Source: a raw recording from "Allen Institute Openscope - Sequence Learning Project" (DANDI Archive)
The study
Head-fixed mice on a running wheel passively watch three 2 s natural movie clips (A, B, C) while two-photon microscopy images four visual cortical areas at two depths each. Random-order sessions precede and follow training on A-B-C. The collection was made to test whether cortical neurons come to predict a learned sequence, and in which areas.

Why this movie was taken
It is one random-order excerpt, with no earlier training on record, 28 min into the session; it was not chosen for its content. Awake male mouse 690567, 140 days old, Cux2-CreERT2;Camk2a-tTA;Ai93; V1, 261 µm deep. GCaMP6f in upper-layer excitatory neurons brightens when a cell fires. Left: fluorescence. Right: dF/F against each pixel's median in this clip, 0% black to +54% white; flickering speckle is noise. 142 frames, about 0.42 s apart (four raw frames averaged), 0-59.32 s; 1.21 µm pixels; smoothed, motion-corrected by the authors, no bleaching correction. Grey-screen onsets: 2.8, 14.8, 28.9, 30.9, 44.9 s; clips fill the rest. Running (cm/s, 3 s means from 0 s): 48 39 27 49 11 0 5 7 9 15 17 7 37 56 55 34 44 41 1 33.

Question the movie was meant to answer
Which parts of the field change in brightness, when, and do the changes relate to clips, grey screen or running?

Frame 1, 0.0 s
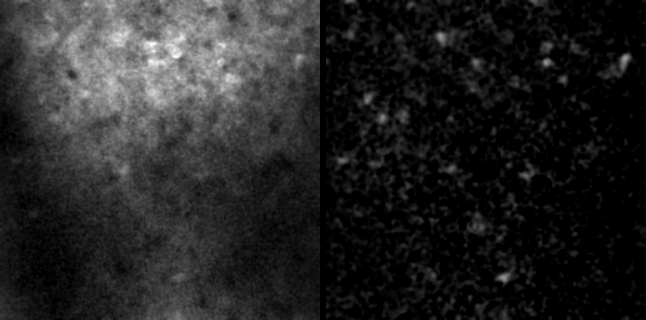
The tissue is layer 2/3 of primary visual cortex in an awake mouse, where excitatory neurons combine input from layer 4, neighbouring pyramidal cells and other cortical areas. When one fires, calcium enters through voltage-gated channels and binds GCaMP6f, which brightens within about a tenth of a second and fades over several hundred milliseconds, so each 0.42 s frame blurs a burst of spikes into one pulse. In other studies, upper-layer V1 cells fire sparsely, each preferring particular image features, and running often raises their gain through arousal-linked neuromodulation and local inhibitory circuits. This excerpt, with no earlier sequence training on record, can show how cells respond to clips, grey screen and locomotion, but not learned prediction.

Now a clip is playing and the mouse is running fast, near 48 cm/s, yet the population is only sparsely active: a dozen or so patches, many about the size of a cell body, stand modestly above their own medians, while most of the field does not. Raw fluorescence is mostly a diffuse haze, probably neuropil (dendrites and axons) with few distinct somata, and the dark gaps are probably vessels or unlabelled cells. The much dimmer half yields noisier dF/F, so weak activity there could be missed. One frame cannot separate visual drive from running.

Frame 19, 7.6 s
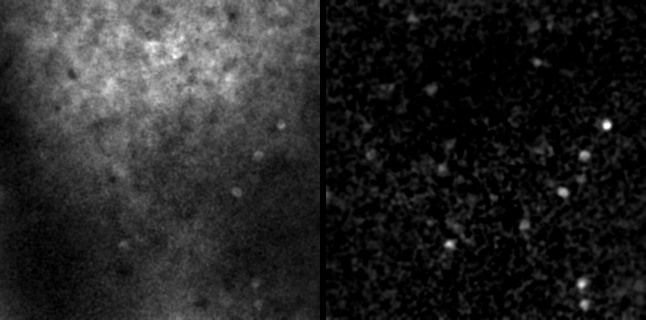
Small, changing groups of neurons fire during the clips, and the population falls nearly silent when the screen goes grey, with one exception. Between 0 and 2.5 s, compact cell-body-sized signals come and go, with different cells active at different moments. At 3.8 s, a second into the grey period, almost all have faded and even the haze sits at or below its median, though the mouse still runs near 39 cm/s. Running alone does not sustain firing here; losing patterned visual input is the likelier cause. Yet at 4.6 s, about 1.8 s into grey, one compact bright-half neuron jumps past the dF/F ceiling, so at least one cell fires strongly without a clip. Vessel-like gaps stay in place, arguing against drift.

At 5.0 s, just after clip C returns, somata remain mostly quiet. By 6.3 s strong transients are back, including a cell also bright at 2.5 s. The stimulus log puts both peaks about 1.5 to 1.7 s into clip C, so this neuron probably responds to a late feature of that clip. By 7.6 s a different set is active, including round somata in the dimmer half, as expected if cells prefer successive image features.

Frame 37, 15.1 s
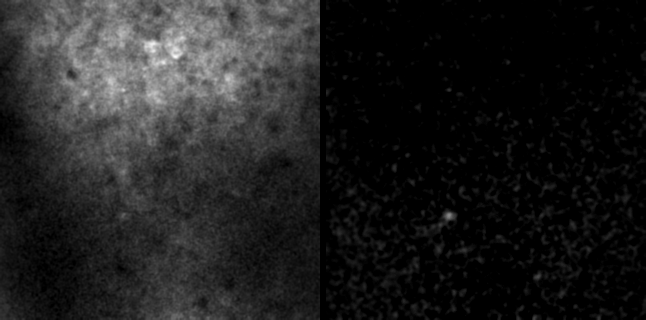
Visual cortex keeps passing activity among small groups of cells, but it also falls almost silent while a clip is still playing, so the link to grey screen is looser than I suggested. One neuron in the dimmer half is active at 7.6 s, weakens by 8.0 to 8.4 s, then passes the ceiling at 8.8 s and stays bright to 11.4 s. GCaMP6f would largely fade in that time, so it probably fired repeatedly. At its 8.8 s peak a thin process appears beside the soma, probably a dendrite carrying calcium. A second, equally strong cell is gone by 10.1 s. Recruitment is broadest at 10.5 to 10.9 s, across the change from clip C to clip A; the cell that follows late C at 2.5 and 6.3 s is again among them, about 1.7 s into C.

At 12.6 s, late in clip A, only a few weak cells remain, and at 13.5 s none stands out. Running averages 49 cm/s before 12 s and 11 after, so lower arousal or weaker drive from those clip moments could contribute. The whole background also drops at 12.6 s, in a well-registered field. Clip A's last moments darken the field in the same way in another area of this mouse, so stray screen light is the likely reason, not the cells. Different cells fire at 13.9 s, despite slow running. By 15.1 s, 0.3 s into grey, one clear soma remains.

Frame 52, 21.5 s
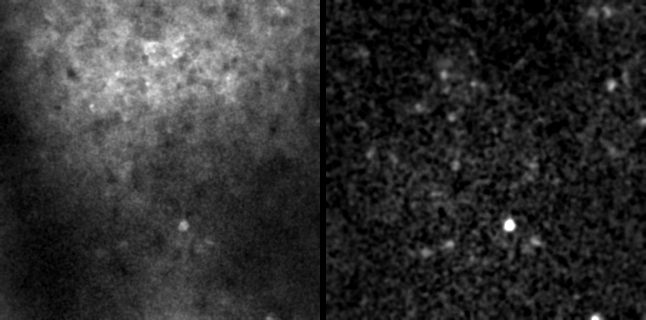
V1 quiets again with the grey screen and re-engages only slowly once clips resume, this time in a mouse that is almost still. At 16.0 s, about a second into grey, only one or two weak cells stand out. Near-silence therefore accompanies grey in both periods so far, at about 39 cm/s and now near zero. This strengthens the visual link, though the lull at 12.6 s shows that silence is not unique to grey. The neuron that fired late in the first grey period stays silent in this one.

Clip C returns at 16.8 s and plays three times. Two somata are active at 17.2 s and no more than four at a time until 18.9 s; about seven are active by 19.8 s, so running is not required for firing. The dim-half neuron that fired repeatedly around 9 s reaches the dF/F ceiling again at 20.6 to 21.0 s. By 21.5 s a round soma, dark at 20.2 s, exceeds the ceiling and stands out in raw fluorescence, probably after a burst of spikes. Another cell nearby, active at 17.2 s, is weakly active again; both times fall about half a second into clip C, which suggests a shared feature.

The background swings field-wide between 19.4, 20.2 and 21.5 s, bright early and dark late in clip C. Screen light following the clip explains this better than neuropil or focus.

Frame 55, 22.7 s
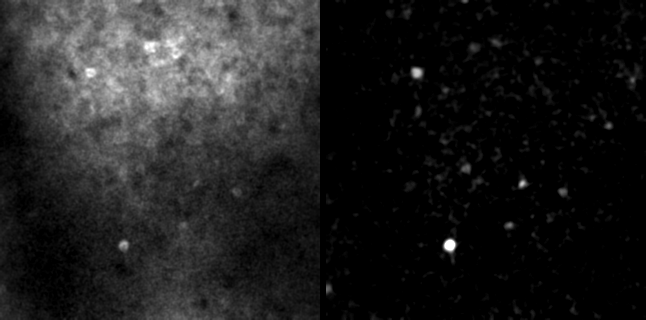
Activity passes from one strongly responding neuron to another within about a second, inside a single 2 s run of clip C, while the mouse barely moves (about 7 cm/s). The round soma that exceeded the dF/F ceiling at 21.5 s dims stepwise to a weak remnant by 22.7 s, as expected when firing slows or stops and calcium is cleared. A second dim-half neuron, faint at 21.9 s, exceeds the ceiling at 22.3 and 22.7 s, probably from a burst or continued spiking. This is the same cell that fired around 9 s and again at 20.6 to 21.0 s. Its last two peaks both come late in clip C, so it may prefer a late feature of that clip, although it stayed quiet late in the clip C that began at 16.8 s. Another soma peaks at 22.3 s, and two more stand out at 22.7 s, one a ring-shaped cell in the brighter half, as when GCaMP6f is excluded from the nucleus. This order fits neurons with different feature preferences, with responses that vary from one repeat to the next.

The background falls, most in the dim half, while these somata brighten, as it does late in other runs of clip C. It therefore does not track their firing and probably follows screen light.

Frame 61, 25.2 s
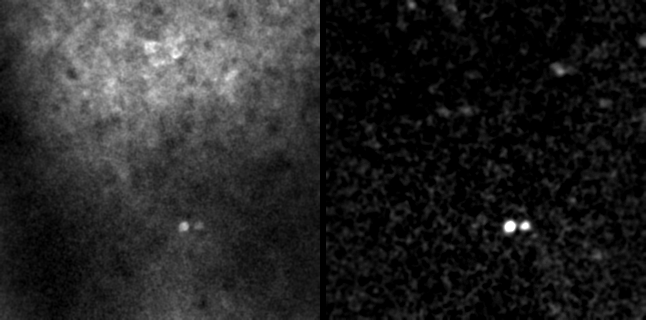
Cortical activity keeps passing between individual neurons, still with little running (7 to 9 cm/s), as clip C gives way to clip A. The soma that exceeded the dF/F ceiling at 22.7 s fades stepwise and is gone by 24.8 s; a tail that long fits calcium clearance with perhaps a few late spikes. A different soma lights up at 23.1 s, just after the switch at 22.9 s, and is lost by 24.0 s, as after one brief burst.

The round soma that peaked at 21.5 s now fires again. Undetected at 24.0 s, it exceeds the ceiling at 24.4 s and stays there through 25.2 s, probably from repeated spikes. Its first burst came early in clip C and this one late in clip A, so it follows no single clip. Its close neighbour, about 20 µm away, joins at 24.8 s and strengthens at 25.2 s. The delay suggests separate but overlapping responses; shared input is possible. The neighbour is already active in the last sample of clip A, so the switch to clip B at 24.9 s did not clearly recruit it.

The background collapses at 23.6 s, 0.6 s into clip A, and recovers one frame later. Clip A produces the same dip at that moment in another area of this mouse, so this is almost certainly screen light, not neuropil calcium.

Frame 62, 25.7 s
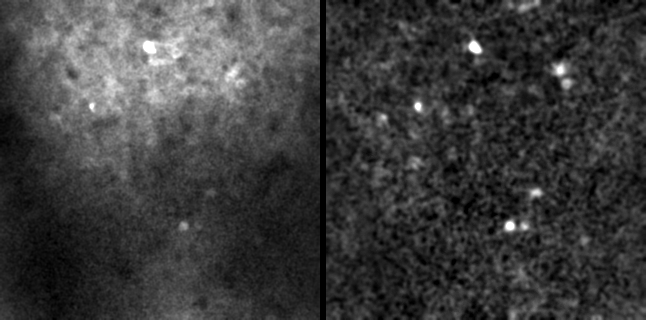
A new set of V1 neurons is recruited as an earlier pair winds down, about 0.8 s into clip B. In the brighter half, a soma undetected at 25.2 s jumps past the dF/F ceiling within one sample and stands out in raw fluorescence. Such a fast rise fits a burst of spikes. A smaller compact spot also lights up, probably a soma clipped by the imaging plane or a thick dendrite. It flared once before, at 13.9 s, about 1.1 s into the previous clip B, so a feature of that clip may drive it. Another cell appears in the dimmer half, a soma already weakly active strengthens, and a close neighbour joins it.

The earlier pair weakens, its late-joining member more steeply, so that cell probably fired only briefly while its partner's calcium outlasts it. Near-simultaneous recruitment of about ten scattered cells suggests a shared drive such as a visual feature in the new clip, but spontaneous co-activity remains possible. Running stays slow, near 9 cm/s. The background rises field-wide as the pair fades and reaches its highest level so far. Clip B brightens the field at this moment in another area of this mouse too, so the rise is almost certainly screen light and exaggerates the weakest signals.

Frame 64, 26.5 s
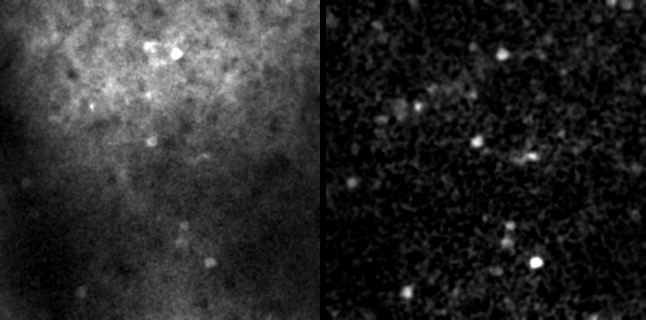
V1 replaces most of its active set again in about 0.8 s, probably within a single clip, since the next expected switch is near 26.9 s. The soma that exceeded the ceiling at 25.7 s drops sharply by 26.1 s and is a faint remnant by 26.5 s, so its burst was probably brief. A nearby soma lights up at 26.1 s with a thin process beside it, probably a dendrite. By 26.5 s the process has faded while the soma stays bright, consistent with faster calcium clearance in a thin compartment, though slight focus movement could also hide it.

Several bright-half cells flare only at 26.1 s. In the dimmer half, one soma rises in two steps past the ceiling, while others appear abruptly at 26.5 s. This staggered recruitment fits changing image features, or spontaneous firing. Running stays slow, near 9 cm/s, and the background falls as new somata brighten, so a field-wide light increase cannot explain them.

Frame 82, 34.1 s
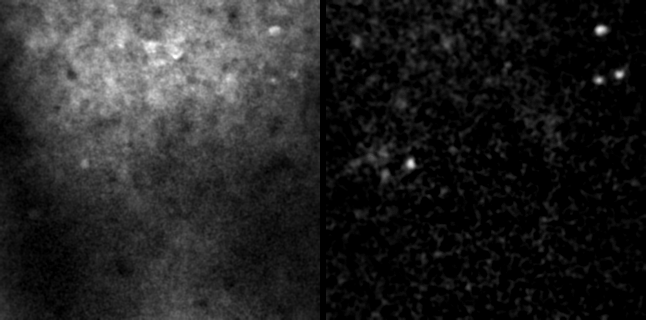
Individual V1 neurons fire strongly during a grey period, so near-silence without patterned input is not the rule my earlier notes suggested. The active set turns over by 27.8 to 28.2 s, near the middle of clip C, when about ten cells are active, three of them strongly. At 29.0 s, only 0.1 s into grey, a soma beyond the dF/F ceiling probably carries calcium from clip-driven spikes; it is the ring-shaped cell of 22.7 s, and both times it rose at the end of clip C. It is gone by 30.3 s.

Two grey periods in a row last until 32.9 s, and up to seven cells are active at once. A dim-half soma fires from 29.4 s. A compact bright-half cell is strong at 30.3 s, weak at 31.6 s and beyond the ceiling at 32.8 s, as if it fired in separate bursts. It is the neuron that fired late in the first grey period, so it may respond to grey itself or to the time since the last clip. Two bright-half somata also pass the ceiling from 30.7 s, one of them again by 32.4 s, and a third from 31.6 s. Recurrent or spontaneous activity could drive them; modest running (15 to 17 cm/s) could contribute.

At 34.1 s, about 1.2 s into clip A, the compact cell and one of these somata persist at weaker levels. Two more cells appear, but there is no broad recruitment.

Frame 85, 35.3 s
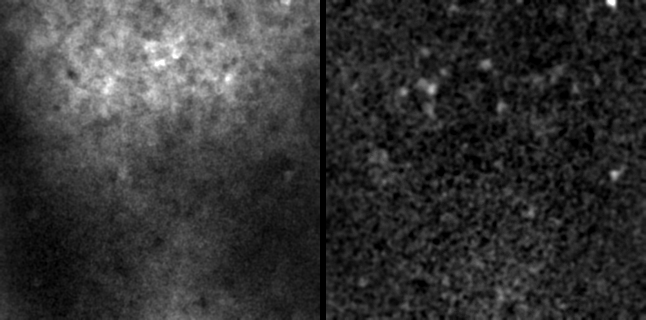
V1 resumes its quick turnover of active cells as clip A gives way to clip C, in a mouse still running slowly (about 7 cm/s). All four neurons that stood out at 34.1 s, including the two active during grey, dim together by 34.5 s. Only one leaves a weak remnant at 34.9 s, so their firing has probably slowed or stopped.

At 34.5 s a close neighbour of that remnant becomes the strongest cell, and another soma appears in the dimmer half even as the background falls; both weaken one frame later. At 34.9 s, at the clip switch, a ring-shaped soma flares in the brighter half. The background in that sample is already well above its usual end-of-A level, so the sample probably includes light from the incoming clip; either clip could have driven this cell. By 35.3 s it is much weaker beside several faint cells, and a soma at the field's edge exceeds the ceiling. The same edge cell reached the ceiling at 19.8 s, about 0.9 s into an earlier clip C, so it may prefer an early feature of C.

The background rises broadly from 34.5 to 35.3 s without matching somatic recruitment. Clip C begins bright, so this rise is probably screen light.

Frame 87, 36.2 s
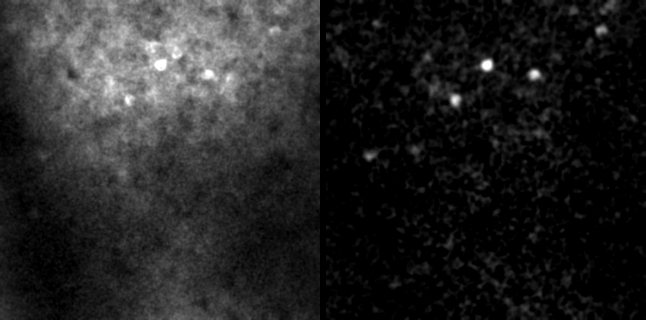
V1 concentrates its strongest firing in a few neurons about 1.3 s into clip C, replacing the cells active earlier in that clip. At 35.8 s the edge soma weakens, while a close pair in the brighter half holds or strengthens and several other cells appear, one of them in the dimmer half. By 36.2 s nearly all of these have faded, so their firing was probably brief.

One recent arrival instead climbs over two samples to a strong signal, suggesting continued spiking. A nearby soma, weak at 35.3 s and undetected at 35.8 s, passes the dF/F ceiling, and another flares from undetected; all three stand out in raw fluorescence. Their joint timing fits a shared input, but a simple preference for this moment of clip C is unlikely, because none of the three fired strongly there in the eight earlier runs of C in this excerpt. Local recurrent input, or a state that varies between repeats, could explain them better.

Mean running jumps from 7 to 37 cm/s after 36 s, so arousal could contribute, though the 3 s averages hide when acceleration began. The background falls field-wide, as it does late in clip C, so it cannot explain these transients.

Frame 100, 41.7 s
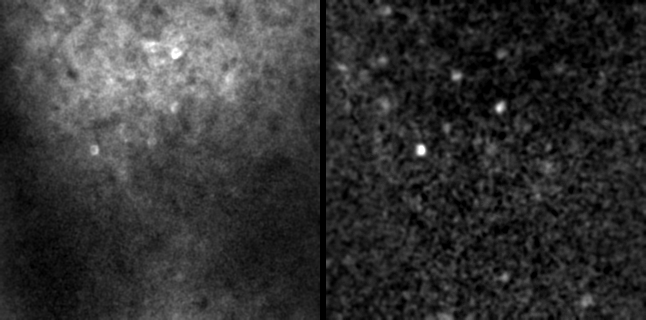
V1 stays sparse although the mouse now runs fast (means of 37, then 56 cm/s), so locomotion does not raise firing generally here. This weakens my suggestion that arousal explained the 36.2 s trio, which largely fades by 37.0 s. At 37.9 s, in clip A, one triangular soma with a short process, probably a pyramidal cell's dendrite, dominates. At 38.3 s about eight cells fire together, including a bright-half soma and a dim-half soma beyond the dF/F ceiling. By 38.7 s nearly all are gone and only the dim-half soma still stands out. The field also darkens as clip A ends, but few cells stand out even against their own surroundings, so the lull is real.

Firing returns within the next clip, C: three bright-half somata are strong at 39.5 s and about ten are active by 40.4 s. By 40.8 s a cell last active at 37.0 s, the ring-shaped neuron of 22.7 and 28.6 s, flares again. Each of its four rises begins in the last half second of a clip C, so a late feature of C probably drives it, though it stayed quiet at the end of earlier runs of C. At 41.7 s, in clip B, another ring-shaped soma passes the ceiling. A cell strong at 39.5 s and weak at 40.8 s is strong again at 41.2 and 41.7 s, so it probably fired again across the switch to B.

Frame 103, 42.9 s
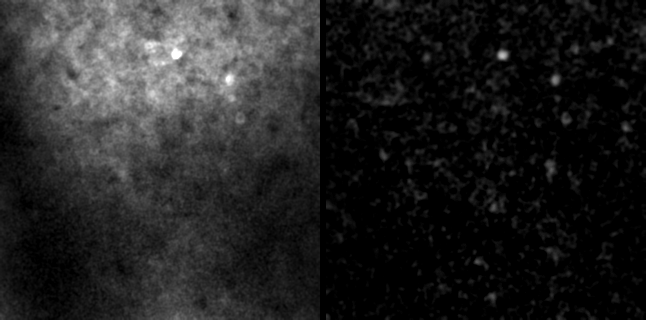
V1 hands activity to a new set of cells and recruits most broadly about 1.6 s into the expected clip, while the mouse runs near 55 cm/s. The ring-shaped soma that exceeded the dF/F ceiling at 41.7 s is weaker at 42.1 s and almost gone by 42.5 s; the other strong cell vanishes within one sample. A persistently bright soma instead jumps past the ceiling at 42.1 s with a short process beside it, probably a dendrite, and stays there at 42.5 s, suggesting continued spiking. Another soma then passes the ceiling from undetected as several weaker cells join, consistent with a shared visual feature or recurrent input.

At 42.9 s, near the next switch, that late soma is only a faint ring and most others are lost. The background falls field-wide too, so calcium decay is probably exaggerated. One bright-half neuron nevertheless strengthens slightly, so it probably kept firing.

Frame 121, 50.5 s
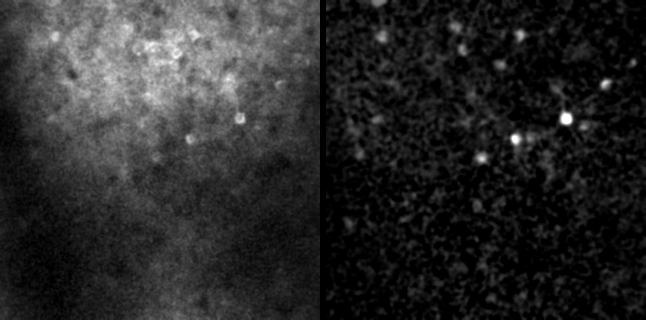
V1 falls almost silent early in grey, yet one neuron fires strongly before the clips return, and broad recruitment comes only later. At 44.2 s, late in clip C, the strengthening neuron from 42.9 s exceeds the dF/F ceiling, with a short process beside it. Half a second into grey it is a dim remnant. One small process-like spot also remains. From 46.3 s, still in grey, a compact cell lights up and passes the ceiling by 46.7 s, while running averages 34 cm/s. It is the neuron that fired late in grey at 4.6 s and from 30.3 s. In each case it starts 1.3 to 1.8 s after the clips stop, so spontaneous spiking alone is a poor explanation; a response to prolonged grey is likelier. It was silent in the one grey period when the mouse stood still, so running may be needed.

Small, different groups follow at 48.0 and 49.2 s. By 50.5 s about ten somata are active, including the ring-shaped neuron that peaked at 42.5 s and a second cell active at both times. Both peaks come about 1.6 s into clip B, which suggests that a feature of B drove these two cells. They did not respond there in the earlier runs of B, so the response is not reliable.

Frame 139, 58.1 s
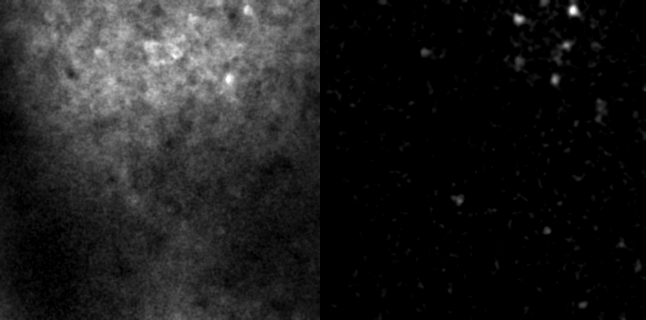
V1 again alternates between lulls and brief, broader recruitment, and running does not set the pattern. The roughly ten cells active at 50.5 s are nearly all gone by 51.7 s, when one bright-half soma stands out. It peaks at 50.9 to 51.3 s, again at 52.2 s amid about eight active cells in clip A, and is still visible at 53.0 s as clip B begins, so it probably kept firing.

By 54.3 s, about 1.4 s into clip B, several somata fire strongly, four bright in raw fluorescence. They lack the ring-shaped neuron of 50.5 s, although clip and moment are nearly the same, so its preference for B is not reliable. At 55.5 s they are faint or undetected while the dim-half background stays raised, as it is early in clip B, so that haze is probably screen light.

Clip B then repeats, and with the mouse barely moving (mean 1 cm/s from 54 to 57 s) the same cells fire at the same moment. One passes the dF/F ceiling at 54.3 and 54.7 s and again at 56.4 and 56.8 s, 1.4 to 1.9 s into each B, and two others recur at 56.4 s. One of those, at the field's edge, also fired near the middle of clip B at 13.9 and 50.1 s. This is the clearest sign here that clip content drives firing. By 58.1 s the first cell is a weak remnant. Another member of the 54.3 s set is active again, now in clip C, beside new cells.

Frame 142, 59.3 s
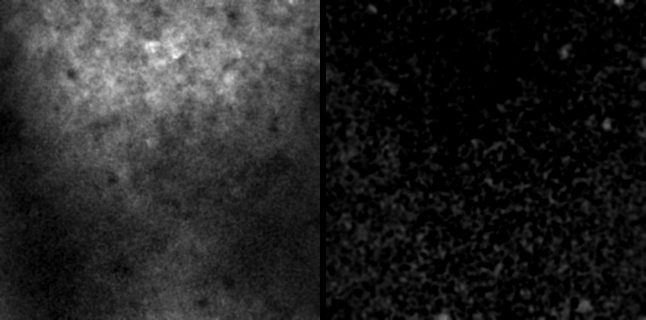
V1 ends the excerpt with another rapid handover, thinning out although mean running rises from 1 to 33 cm/s. The soma strongest at 58.1 s, about 1.2 s into clip C, stays bright at 58.5 s, so it probably kept firing. It also fired 1.1 to 1.3 s into three earlier runs of C, at 20.2, 40.0 and 48.0 s, so a feature at that moment probably drives it on some repeats. It is a faint remnant by 58.9 s and undetected at 59.3 s. A second strong cell is lost within one sample, as after a brief burst. A triangular soma instead appears at 58.5 s and fades stepwise, while another strengthens from weak to a clear peak at 58.9 s, then disappears.

By 59.3 s, about 0.4 s into clip B, only a few weak somata remain, one carried over from 58.9 s. Clip B has usually begun with a lull and recruited most cells from about 1.2 s, perhaps because effective features come late. The dim-half haze rises without matching somatic firing, from the dark end of C toward the bright start of B, as screen light would.

Overall, clips bring shifting, sparse ensembles, and some cells return at the same moment of the same clip, though not on every repeat. In other mice, layer 2/3 V1 cells answer a repeated movie in sparse episodes that are precise in time but variable in strength across weeks (PMC8397750). Grey reduces but does not abolish firing, and running alone predicts little.

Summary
Layer 2/3 pyramidal neurons in V1 combine visual and recurrent input. When they spike, calcium enters and GCaMP6f brightens. In this excerpt they worked as sparse, rapidly changing ensembles, with usually two to ten cells active at once. At 0.0 s a dozen or so cell-sized patches were weakly active, and activity then passed between neurons, often within a second. A round soma peaked at 21.5 s and fired again from 24.4 s; another neuron peaked near 9, 21 and 22.5 s. Broader recruitment came at 10.9, 25.7–26.5, 27.8, 42.5, 50.5 and 54.3 s. Repeated or prolonged peaks imply continued spiking, while signals lost within a sample or two suggest brief bursts.

Some neurons returned at the same moment of the same clip: one late in clip C at 22.7, 28.6, 36.6 and 40.8 s, another 1.4–1.9 s into two successive runs of clip B (54.3 and 56.4 s). Activity fell close to silence in grey at 3.8 and 16.0 s, but several cells fired strongly in the long grey period (29.4–32.8 s), and one fired late in three of the four. Lulls also occurred during clips, at 12.6–13.5 and 38.7 s. By 59.3 s only a few weak somata remained.

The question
The movie answers this largely, using the stimulus log. Scattered, cell-sized spots brighten briefly and in changing combinations, and a field-wide haze swings separately. Clips matter: measured against local surroundings, about 5.2 cells were active per sample during clips and 2.5 in grey after its first half second. Active patterns were also more alike for the same clip than for different clips, beyond chance when clip labels were shuffled. The link is loose, since most cells skipped many repeats and some fired in grey. Running had no clear effect during clips: about 4.7 active cells per sample below 12 cm/s and 5.5 above 36 cm/s. Running is averaged over 3 s and there are only four separate grey periods, so modest gain effects remain unresolved.

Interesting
1. One compact bright-half neuron fired late in grey at 4.6, 30.3–32.8 and 46.3–47.1 s, starting 1.3–1.8 s after the clips stopped, and outside grey showed little beyond its decaying tails. It stayed silent in the one grey period when the mouse stood still. It may signal prolonged absence of pattern, perhaps only during running. Confidence is moderate: three of four periods, one cell picked from about 130. Test it across all grey periods with running and pupil traces.

2. Clip-locked cells were unreliable. A ring-shaped neuron and a second cell peaked 1.6 s into clip B at 42.5 and 50.5 s, but not at that moment of the other runs of B; one late-C cell answered only early in the excerpt (2.5, 6.3 and 10.5 s) and another only from 22.7 s on. Gain may drift with state, or chance may contribute. Compare each cell across all repeats of the session.

3. The haze is mostly screen light, with high confidence. Its time course repeats with each clip (a dip 0.6 s into A, a peak 0.4–1.2 s into B, dark clip ends), and it has nearly the same course and size in another area of this mouse, where it adds equally to dim and bright tissue. A smaller component that scales with tissue brightness falls about 4–5% in grey and is probably quieter neuropil. Repeat with the laser blocked or the screen shielded.

